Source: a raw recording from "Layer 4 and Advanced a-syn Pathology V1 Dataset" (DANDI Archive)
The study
Alpha-synuclein preformed fibrils, which seed Lewy-like aggregates, were injected into mouse primary visual cortex (V1). Neuronal calcium was then imaged in vivo, in layer 4 at 3-6 months after injection and, in Thy1-jRGECO1a mice, at 11-13 months.

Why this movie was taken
It is one of many runs collected to follow cortical activity at an advanced stage after injection. It is a spontaneous run from live mouse 1160 at 13 months; the file does not say whether this mouse got fibrils or was a control. Two-photon imaging of jRGECO1a, a red calcium indicator in excitatory neurons, which brightens when they fire and does not label aggregates. Left: fluorescence, fixed contrast. Right: dF/F of the same field against each pixel's 30th percentile in the clip, 0% black to +13% white; fine speckle is noise and embossed edges are tissue motion. Raw rate 10 Hz; 4 raw frames averaged per movie frame (0.4 s apart), 0-59.6 s, from the middle of a 3000-frame run. Frames were rigidly aligned and smoothed in time and space, so brief or weak events are blunted. Scale and depth are not given; the view may be rotated or mirrored. The clip was not chosen for its content and may be uneventful.

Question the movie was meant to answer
What spontaneous calcium activity, if any, occurs in this V1 field, where and when?

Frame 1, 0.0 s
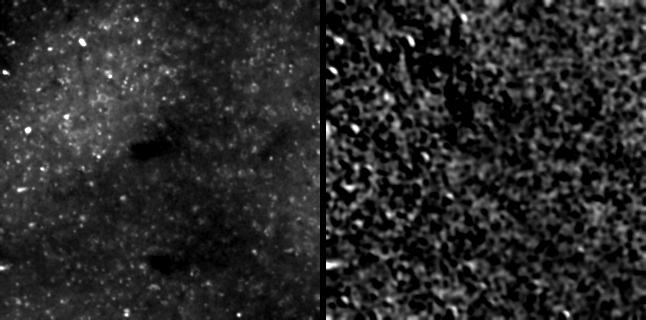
Excitatory neurons of mouse visual cortex fill this field with jRGECO1a, whose brightness follows their intracellular calcium. When a neuron fires, voltage-gated channels admit calcium, the indicator brightens quickly, and it dims as pumps and buffers clear the ion, with a half-decay of only about 0.11-0.18 s in Thy1-jRGECO1a lines [PMC6181368]. Averaging here would stretch one burst to about a second, so anything longer needs continued spiking. Without a visual task, firing should reflect recurrent cortical drive and arousal, and the run asks which cells still join in at this advanced age. Seeded alpha-synuclein could disturb synapses and excitability, but this mouse's treatment is unknown.

The neurons give no convincing calcium event at the start. Faint rings, probably cell bodies with indicator excluded from the nucleus, lie in a diffuse haze of neuropil, the mesh of dendrites and axons, and none stands out in dF/F as a cell-shaped rise above the speckle. The compact bright puncta are probably lysosomal indicator deposits, known for jRGECO1a in cortical neurons [PMC4846379], or age-related lipofuscin; they should not be read as synuclein aggregates or as firing cells. Their sharp dF/F flecks fit a small tissue displacement. Blood vessels, which lack indicator, probably make the dark gaps and shade the tissue beneath. Sparse or single-spike firing could still be hidden by noise and smoothing.

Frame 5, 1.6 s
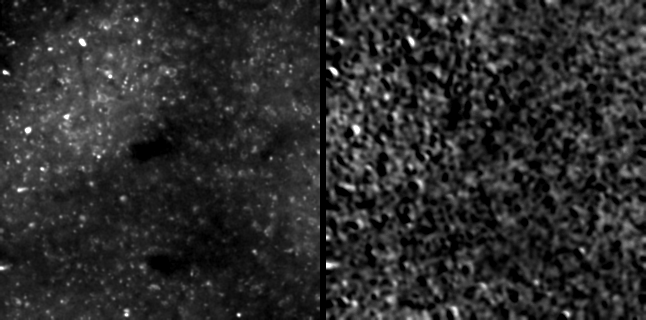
The neurons still show no cell-shaped calcium transient: none of the faint ringed somata brightens and then decays.

The main change is diffuse. Neuropil in the brighter, upper-left tissue stays low in dF/F until 1.2 s, then lifts by about 1.5% by 1.6 s, more than the tissue elsewhere, and a dark patch beside the central vessel gap shrinks. Summed weak input to many dendrites and axons could raise neuropil calcium this way. A change in blood absorbing light overhead should brighten the deposits in proportion, yet they do not rise with the haze; a small depth shift remains possible. In support of some tissue change, a narrow streak along a thin, probably capillary, gap fades by 0.8 s, and a vessel gap at the right also changes shape. Neither behaves like a firing process.

The puncta keep their sharp dF/F flecks throughout, far steadier than spiking, which supports the displacement reading. Spontaneous activity therefore remains undemonstrated here, not excluded.

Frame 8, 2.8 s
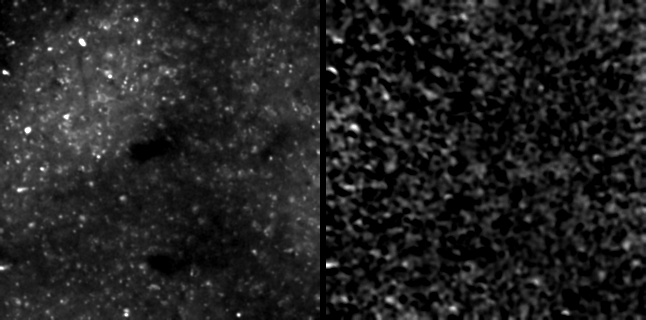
The neuropil brightens together across the whole field, then dims, while no individual soma stands out. The diffuse dF/F lift already under way by 1.6 s peaks at 2.0 s, having climbed about 2% in 0.8 s. The gain is largest in the upper-left tissue, though every quarter of the field ends near 3%, with the least around the central vessel gap. It fades by 2.4 s and falls below its 1.6 s level by 2.8 s.

A brief volley of shared input, from recurrent cortex or a change in arousal, could load many dendrites and axons with calcium and clear at about this speed. Two observations favour it. The puncta keep nearly the same flecks through the rise, so in-plane displacement explains it poorly. Their brightness above the surroundings also does not follow the haze up or down, as it should if blood absorbed less light overhead. By 2.8 s their bright and dark edges have changed orientation, so movement contaminates the decline, and a depth shift that changes haze more than deposits is still possible. This is one of the better candidate population events, not a demonstrated one.

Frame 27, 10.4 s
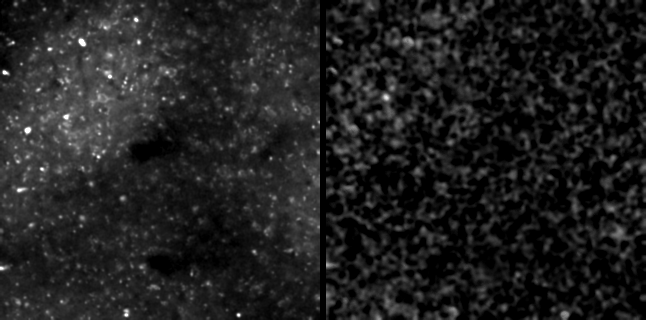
The tissue shifts at about 4.0 s, and no neuron shows a clear calcium transient. Puncta across the field gain hard bright-and-dark edges together, and dF/F rises in patches at the left and right margins. Most of this is gone by 5.2 s. Firing would not outline inert deposits in one shared direction, so brain motion is the likely cause, probably from the mouse moving; any arousal-linked calcium would be buried in it.

The neuropil falls to a dip at 4.8 s as the tissue settles, then holds a weak, broad plateau from 5.6 to 8.0 s and drops by 9.2 s. By 10.4 s it stays raised mainly in the upper-left tissue while the right side is low. The thin capillary gap there is fainter again, so a depth change explains this at least as well as local synaptic drive.

One small spot in that tissue, away from the brightest puncta, has been raised by several per cent since the clip began and merely swells near 6.4 and 10.4 s. It could be a weakly active soma or process, but it has no onset or decay, so a structure resting slightly off its usual focus is at least as likely.

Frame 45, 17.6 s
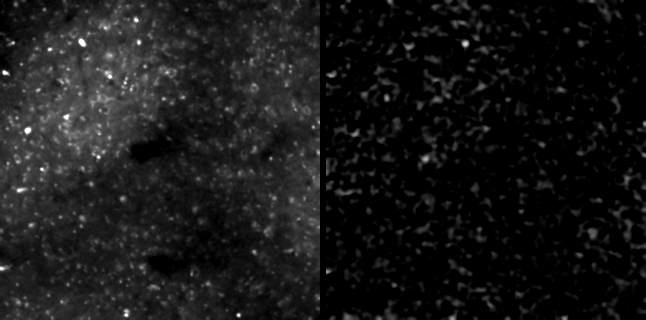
The neurons still give no convincing calcium transient, and the neuropil signal sinks overall. Its diffuse dF/F falls by 12.8 s, recovers broadly at 14.0 s, then falls again to a low level by 17.6 s. Fading recurrent or arousal-related input could lower calcium across many dendrites and axons. However, the thin, probably capillary, gap is clearer at 17.6 s than at 10.4 s, so a depth shift or altered blood absorption remains at least as likely.

The small spot in the upper-left tissue stays in place through every sampled frame and weakens from about 15.2 s. One jRGECO1a transient would clear much sooner, so only repeated firing could sustain it; slow focal drift is a simpler explanation, which weakens the earlier suggestion of an active soma or process. Two compact spots prominent at 17.6 s lie almost on existing bright puncta, so they are probably deposits shifting slightly rather than neurons firing.

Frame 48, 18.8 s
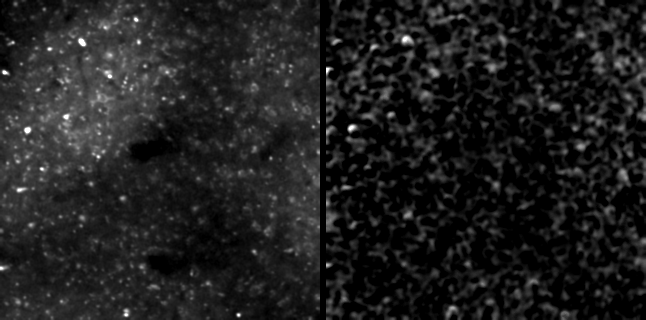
The neuropil brightens broadly after its low, with no soma standing out. Its dF/F stays low through 18.0 s, rises across the field by 18.4 s and climbs further by 18.8 s, most in the upper tissue and along the right side, least around and below the central vessel gap. Shared recurrent or arousal-related input could load many dendrites and axons with calcium over this time, and the rise has not yet peaked.

The tissue is moving too. By 18.8 s several bright deposits at the left gain flecks along the same edge, which fits a common displacement. At 18.4 s a short streak also appears beside the largest deposit, along the thin, probably capillary, gap, as when that gap blurred before. A depth shift is therefore at least as likely as synchronous input. The two compact spots prominent at 17.6 s are gone, consistent with shifting deposits.

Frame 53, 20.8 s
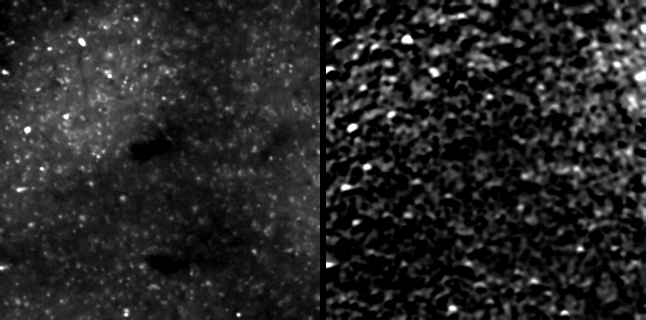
The tissue moves again, and no neuron gives a clear calcium transient. The broad lift at 18.8 s does not build into a field-wide peak. Instead dF/F concentrates in the upper-left tissue and along the right margin by 19.2-19.6 s, with a faint band beside the central vessel gap, as if that edge shifted. Deposit flecks soften at 20.0 s, then sharpen together by 20.8 s, when the surrounding tissue takes on the same embossed grain, so brain displacement is the likely cause.

Neuropil near the right margin stays raised through the quieter 20.0 s frame and brightens further. Local synaptic input could sustain that, but this margin also rose with the movement near 4.0 s, so uneven tissue shift is at least as likely.

A faint small ring right of centre, shaped like a soma with a dark nucleus, appears at 19.2-19.6 s and is gone by 20.0 s. It could be weak firing, but it is barely above the speckle, and temporal smoothing could carry noise across both frames.

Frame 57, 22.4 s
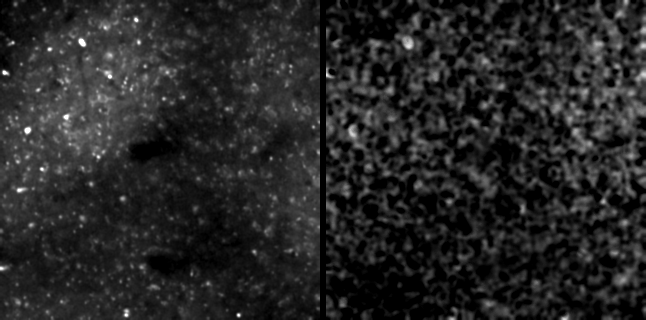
The brain settles back after its displacement, and the neuropil stays weakly raised. Deposit flecks and the embossed grain persist through 21.6 s, then fade together by 22.0 s; the brightest rise at the right margin goes with them, so that part was mostly movement. A smoother dF/F lift remains and broadens by 22.4 s across the upper and right tissue, while the lowest tissue at the left stays low. Because it outlasts the flecks, lateral displacement explains it less well. Shared synaptic input, perhaps arousal-linked after a movement, could load dendrites and axons with calcium, but a residual depth shift or altered blood absorption remains possible.

Near the lower right, a faint soma-sized patch at 20.8-21.2 s is lost by 21.6 s, and a neighbouring patch is clearest at 22.0 s and weaker by 22.4 s. Either could be a weakly firing neuron, but both are barely above the speckle and overlap the movement, so neither is a convincing transient.

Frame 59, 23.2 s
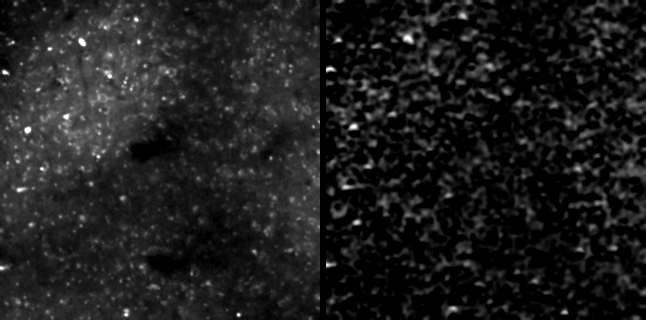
The neuropil loses the diffuse lift it carried at 22.4 s, and no neuron shows a clear calcium transient. Its dF/F falls at 22.8 s and again by 23.2 s, by about 1.4% in 0.8 s, most plainly in the upper and right tissue, leaving a weak remnant there. Calcium cleared from dendrites and axons after a brief shared input could fall this fast.

The brain moves during the fall, however. By 23.2 s several deposits carry flecks along the same upper edge, and the grain is drawn out sideways. Lateral shift explains the flecks but not a loss of haze. The deposits do not dim with the neuropil, which argues against blood absorbing more light overhead, and neither the thin capillary gap nor the resting soma rings become clearly crisper, so a depth change is possible but not shown. The lift remains an unproven population event.

A faint, soma-sized ring near the left margin is clearest at 23.2 s. It could be a neuron beginning to fire, but it coincides with the movement, so displacement of a labelled soma's rim is at least as likely.

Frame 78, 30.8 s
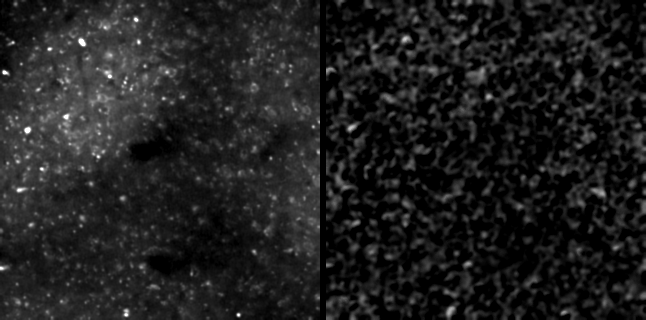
The neuropil brightens and dims as a whole three times, and one small spot becomes the interval's best candidate for local firing. Diffuse dF/F is raised at 24.4 s, low at 25.6 s, raised evenly at 27.2 s, low again at 29.6 s and partly raised by 30.8 s, mostly in the upper tissue. At 27.2 s the deposits carry almost no flecks, so lateral displacement explains that lift poorly. Shared synaptic input could cause it, but so could a depth or blood-absorption change. At 28.4 s slanted grain and hard flecks mark brain movement instead.

Below the right-hand vessel gap, a roughly soma-sized spot is bright at 28.4, 29.6 and 30.8 s, outlasting the movement while its surroundings darken. Repeated firing of one neuron could sustain this, but it is weak, and slow focal drift remains possible. A rounder spot nearer the centre appears only during the movement. The left-margin ring from 23.2 s does not persist, which favours displacement.

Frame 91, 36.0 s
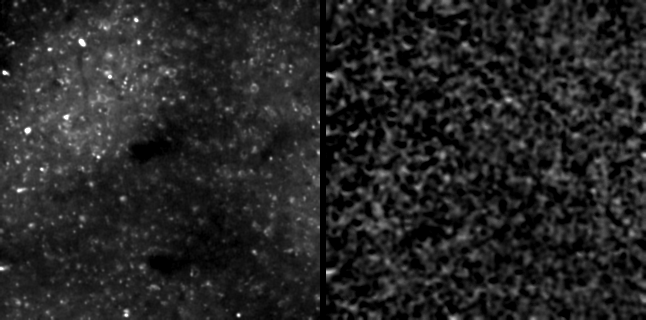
The neuropil dims across the field and then brightens in steps, with no convincing transient in any soma. Diffuse dF/F drops by 31.6 s and stays flat and low to about 32.8 s. It begins to recover from 33.2 s, jumps by more than 1% between 34.0 and 34.8 s, eases at 35.6 s and is rising again by 36.0 s, by then more in the right-hand tissue than the upper left. Two surges a second or so apart suit repeated volleys of shared synaptic input better than one smooth build-up. The deposits gain little brightness during the first rise and the thin capillary gap stays fairly clear, which weakens altered blood absorption and, slightly, a depth shift. By 36.0 s the grain is drawn sideways in places, so movement again contaminates the signal.

The spot below the right-hand vessel gap stays in place throughout. It keeps or gains contrast while its surroundings dim at 32.4 s, peaks near 34.8 s at about 9% over them, and drops to less than half that by 35.6-36.0 s. Part of it therefore varies on its own, but it never returns to baseline. Only repeated firing could sustain a neuron's signal that long, so slow focal drift looks likelier.

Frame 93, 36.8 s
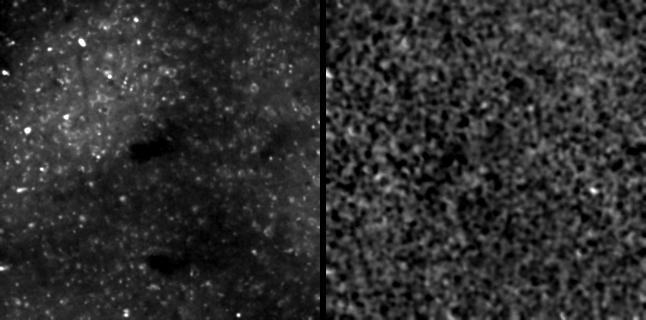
One small structure, possibly a neuron, brightens again as the neuropil rises. The spot below the right-hand vessel gap, nearly lost at 36.0 s, brightens at 36.4 s and further at 36.8 s, in the same place, from about 4% to 8% over its surroundings. A burst of spikes could load a soma or thick dendrite with calcium this fast. However, this only restores the level the spot held at 34.8 s, on a pedestal present since about 28 s, so it is a rebound rather than a first event. Its compact shape, about soma-sized or slightly smaller, shows no dark nucleus, so the compartment is uncertain. The sideways grain relaxes meanwhile and other deposits gain no matching flecks, which argues against shared lateral displacement, though a small structure moving into focus remains possible. Calcium from one burst should be gone within about a second, even after averaging.

The neuropil's diffuse lift also continues, to nearly 3%, most in the upper-right tissue and least around the central vessel gap and in the upper left. Because it outlasts the sideways grain, lateral movement explains it poorly; shared synaptic input, depth shift or altered blood absorption all remain possible.

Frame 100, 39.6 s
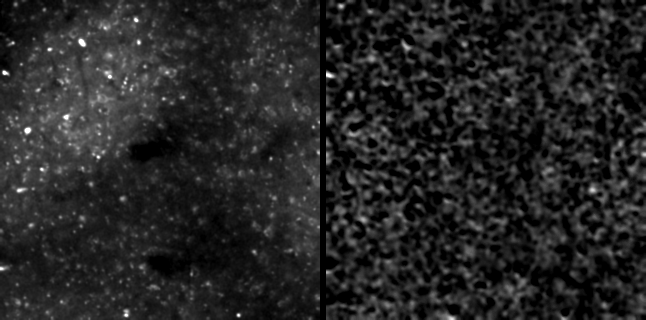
The candidate neuron's signal falls after 36.8 s at a rate that would suit calcium clearance, but it then returns without a second clean decay. The spot below the right-hand vessel gap weakens at 37.2 s, is faint by 37.6 s at about half its peak, brightens again by 38.4-38.8 s and keeps gaining contrast to 39.6 s. A short burst followed by further spiking could do this in a soma or thick dendrite. Its first dimming and recovery coincide with a fall and rise in the neuropil and with slanted grain at 37.6 s, so focal shift remains a good explanation for that part. After 38.8 s the two separate: the spot stands out more as the neuropil falls, so a field-wide change in light does not drive it.

The neuropil never returns to baseline here. It eases at 37.6 s, peaks again at 38.4-38.8 s, especially in the right-hand tissue, then falls by 39.6 s to about half its peak. Shared synaptic input could cause this pulse, but the deposits dim and brighten alongside it, which keeps a depth shift or altered absorption plausible. No ringed soma joins in convincingly.

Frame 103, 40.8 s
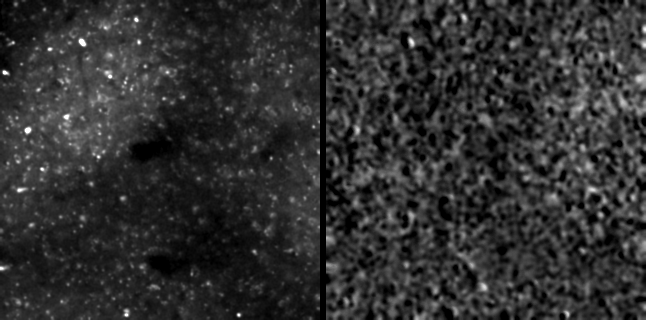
The neuropil falls to a dip and then brightens within about a second, while the earlier candidate neuron loses support. Diffuse dF/F dips to about 1% at 40.0 s, recovers at 40.4 s mainly in the right-hand tissue, and is broadly raised to about 3% by 40.8 s, still strongest there. Shared synaptic input could load dendrites and axons this quickly. However, the deposits brighten by nearly the same fraction over the same 0.8 s, and deposits hold no fast calcium signal, so a depth shift or less absorption by blood is likelier for this step. The brain is also moving: by 40.8 s the largest deposit gains a sharp fleck, the grain is embossed and the thin capillary gap looks fainter.

The spot below the right-hand vessel gap fades by 40.0 s and at 40.4 s is only a bent, weak edge, then becomes a bright edge beside a dark patch at 40.8 s. Displacement of a small labelled structure makes such a pair; firing would not, which weakens the 36.8 s reading of a transient.

Just above the central vessel gap, a soma-sized patch emerges at 40.4 s and persists at 40.8 s. It could be a weakly firing neuron, but it does not exceed the speckle.

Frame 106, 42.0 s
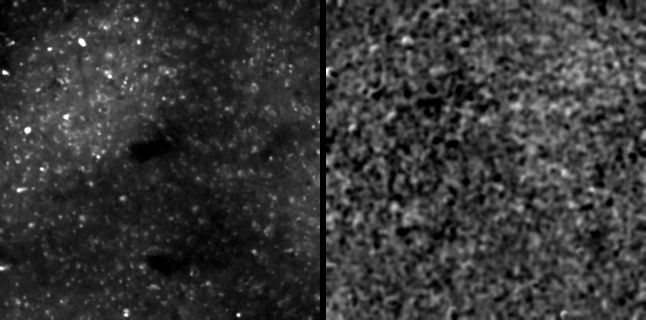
The neuropil climbs to its highest level so far. Diffuse dF/F keeps rising from 40.8 s through 41.2 and 41.6 s and by 42.0 s averages nearly 4%. The rise is lopsided: nearly 5% in the upper-right tissue and over 4% in the lower right, against about 3% in the upper left, which is nonetheless close to its own best. Shared synaptic input, heavier on one side, could load dendrites and axons this way. Across this last climb the deposits do not brighten with the haze, unlike the step before it, so altered blood absorption explains it less well. Hard flecks and embossed grain soften by 41.6 s, so lateral shift explains it poorly too. They return as the brain moves again at 42.0 s, and a tilt or uneven depth change remains possible.

The structure below the right-hand vessel gap peaks at 41.2 s, at about 11% over its surroundings, persists at 41.6 s and fades by 42.0 s to half that. The dimming would suit calcium clearance, but its flattened, streak-like shape and start during movement favour a displaced process or deposit over a firing soma.

The soma-sized patch above the central gap is no longer distinguishable from the speckle.

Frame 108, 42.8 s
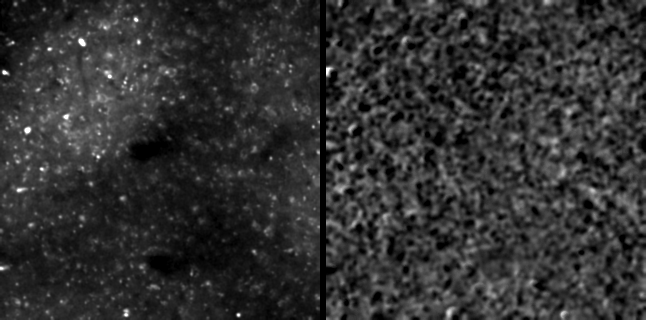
The neuropil passes the peak of its largest lift, and no neuron shows a clear rise and decay. Diffuse dF/F holds near 4% at 42.4 s, still strongest in the right-hand tissue, then eases by 42.8 s to about 3%, with the upper tissue losing most. The field is more even but still well above almost anything before this bout, so if synaptic input drives it, that input has slackened rather than stopped.

Calcium clearing from dendrites and axons could fall this fast. However, deposits sharpen their flecks at 42.4 s and lose brightness in about the same proportion as the neuropil by 42.8 s, so movement in depth or altered absorption is at least as likely for this drop.

A small spot beside and below the right-hand vessel gap stays in place through all three frames at about 5-6% over the haze. It could be a weakly active soma or process, but without an onset or decay it may equally be a structure held slightly off its baseline focus.

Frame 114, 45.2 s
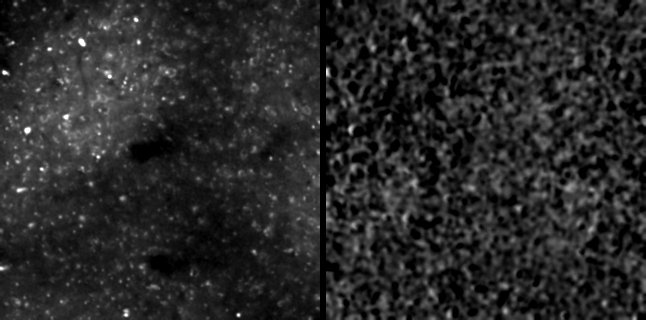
The neuropil surges once more and then retreats without reaching baseline, and no ringed soma gives a convincing transient. From about 2.6% at 43.2 s, diffuse dF/F builds to about 3.4% at 44.0-44.4 s, second only to the peak near 42.4 s and again strongest in the right-hand tissue. It then falls to about 2% by 45.2 s, first and furthest in the upper left, while the lower and right-hand tissue stays raised. A further bout of shared synaptic input riding on a sustained one could load and partly clear dendrites and axons this way. Deposit flecks are soft during the rise, so lateral displacement explains it poorly; they sharpen at the left from 44.4 s, and the thin capillary gap is somewhat clearer by 45.2 s while deposits dim slightly, so a depth shift remains at least as likely for the fall.

The structure below the right-hand vessel gap keeps its flattened, streak-like shape until about 44.4 s and then fades with its surroundings, which fits a displaced process better than a firing soma. A small spot above that gap appears at 43.2-43.6 s and is lost by 44.0 s; weak, brief firing is possible, but it barely exceeds the speckle.

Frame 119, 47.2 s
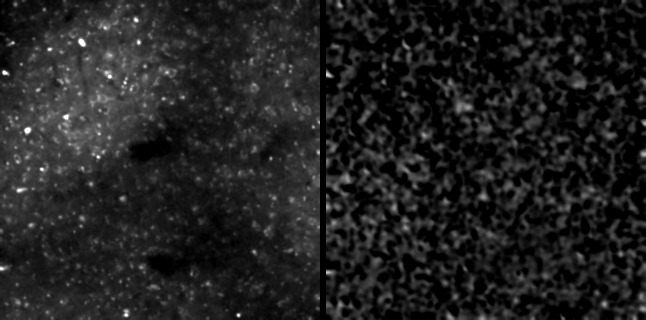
The neuropil winds down from its long raised bout, while no ringed soma shows a clear rise and decay. Diffuse dF/F pauses near 2% at 45.6-46.0 s, held up by the right-hand and lower tissue while the upper left is already near 1%, then falls steadily from 46.4 s to about 1% by 47.2 s, when much of the upper-right tissue is dark. Withdrawal of shared synaptic input could let dendrites and axons clear calcium, but at this pace clearance is not limiting, so the input itself would have to fade over seconds. The deposits lose brightness in about the same proportion and fine structure softens, so a slow depth shift or altered blood absorption fits at least as well.

The structure below the right-hand vessel gap returns as a short slanted streak at 46.0-46.4 s, weakens by 46.8 s and is nearly lost by 47.2 s. A process firing briefly could do this, but its shape and repeated reappearance still favour shifting focus.

Above the central vessel gap, a soma-sized patch, faint from about 46.0 s, stands out at 46.8-47.2 s while its surroundings darken. Weak firing is possible, but at about 2% over its surroundings it barely exceeds the speckle.

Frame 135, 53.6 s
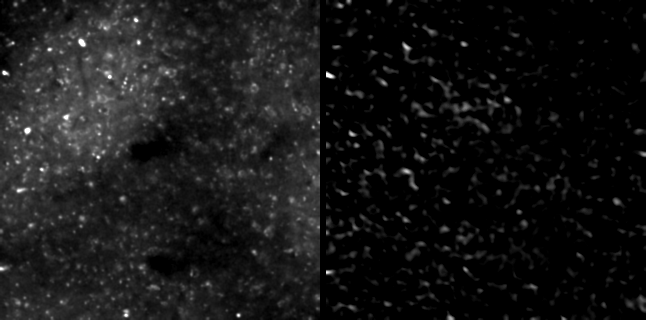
The neuropil gives one broad lift and then sinks to its lowest levels in the clip so far, with no convincing transient in any soma. Diffuse dF/F is widespread at 48.4 s, falls by 49.2 s, is partly raised toward the lower left at 50.4 s, nearly vanishes at 51.6 s, recovers weakly at 52.4 s and is very low again by 53.6 s. Shared synaptic input, loading and then leaving dendrites and axons, could cause the first pulse. From 48.4 to 53.6 s, however, the deposits lose about 3% of their brightness, as much as the neuropil loses, and fine structure is at its softest. By 53.6 s slanted grain and hard flecks mark movement, and the right-hand vessel gap is longer. A depth shift, or less light reaching the tissue, therefore probably explains most of the final low.

Above the central vessel gap, the patch seen at 47.2 s blurs into the lift; later patches there are displaced or streaky, weakening the case for one firing neuron. A soma-sized patch at lower left, about 4% over its surroundings at 50.4 s, is down to half by 51.2 s. It could be brief firing, but a curved edge near it at 53.6 s suggests a shifting rim.

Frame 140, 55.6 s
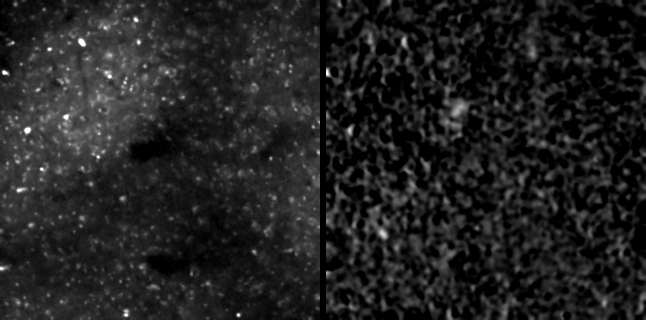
A small structure at lower left switches on abruptly, the strongest local candidate for firing so far. It is at baseline at 54.8 s, emerges at 55.2 s and stands about 11% above its surroundings by 55.6 s, a step about as sharp as the averaging allows. Earlier in the clip it never exceeded about 4%, even with similar sideways displacement, so lateral shift explains it poorly. A burst could load calcium this fast. The shape, about twice as long as wide and without a dark nucleus, suits a dendrite or grazed soma better than a ringed one. A labelled structure entering focus remains possible, because the tissue refocuses now.

The neuropil recovers meanwhile. Diffuse dF/F is still low at 54.0 s, builds slowly through 54.8 s and spreads widely by 55.2-55.6 s, mostly in the lower tissue. Deposits and fine structure regain contrast with it, so return to the usual depth probably contributes beside any shared synaptic input.

A broader patch above the central vessel gap condenses from a loose raised area at 54.4 s and brightens through 55.2-55.6 s, but only to about 3-4% over its surroundings, and it rises with the refocusing, so repeated firing is a weak reading there.

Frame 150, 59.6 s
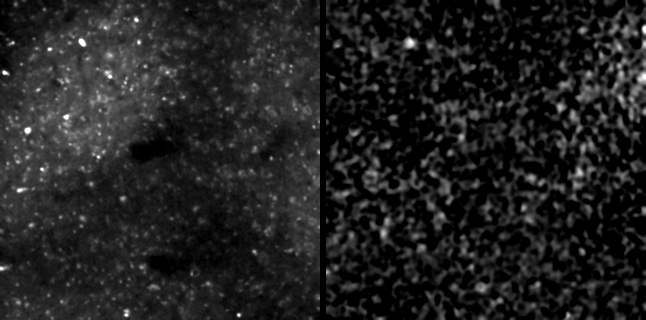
The lower-left structure keeps its signal to the end, leaving it the best local candidate for firing but not a clean transient. It peaks near 12% over its surroundings at 56.0 s, sags to about 8% at 57.2 s, peaks again at 58.0 s and is still near 10% at 59.6 s, when rising surroundings make it less conspicuous. One jRGECO1a transient would be gone within a second, so a neuron would have to fire repeatedly; two peaks fit that. It stays in place while the brain shifts and blurs at 56.8-58.8 s, which argues against simple displacement, but without a return to baseline a lasting change of position or focus remains possible.

The neuropil dims and then rebounds. Diffuse dF/F falls by 56.4 s, nearly vanishes in the upper-right tissue at 56.8 s, and stays mostly low through 58.8 s while the deposits carry hard flecks. By 59.6 s the flecks soften and the signal rises, most at the right margin. Return from a displacement is likelier than synaptic input, as this margin rose with earlier movements.

The patch above the central gap dims by 56.4 s with its surroundings, and a loose raised area lingers. The round spot at 59.6 s lies on the largest deposit.

These last seconds thus offer one plausible active structure but no secure somatic transient; weaker activity may be hidden.

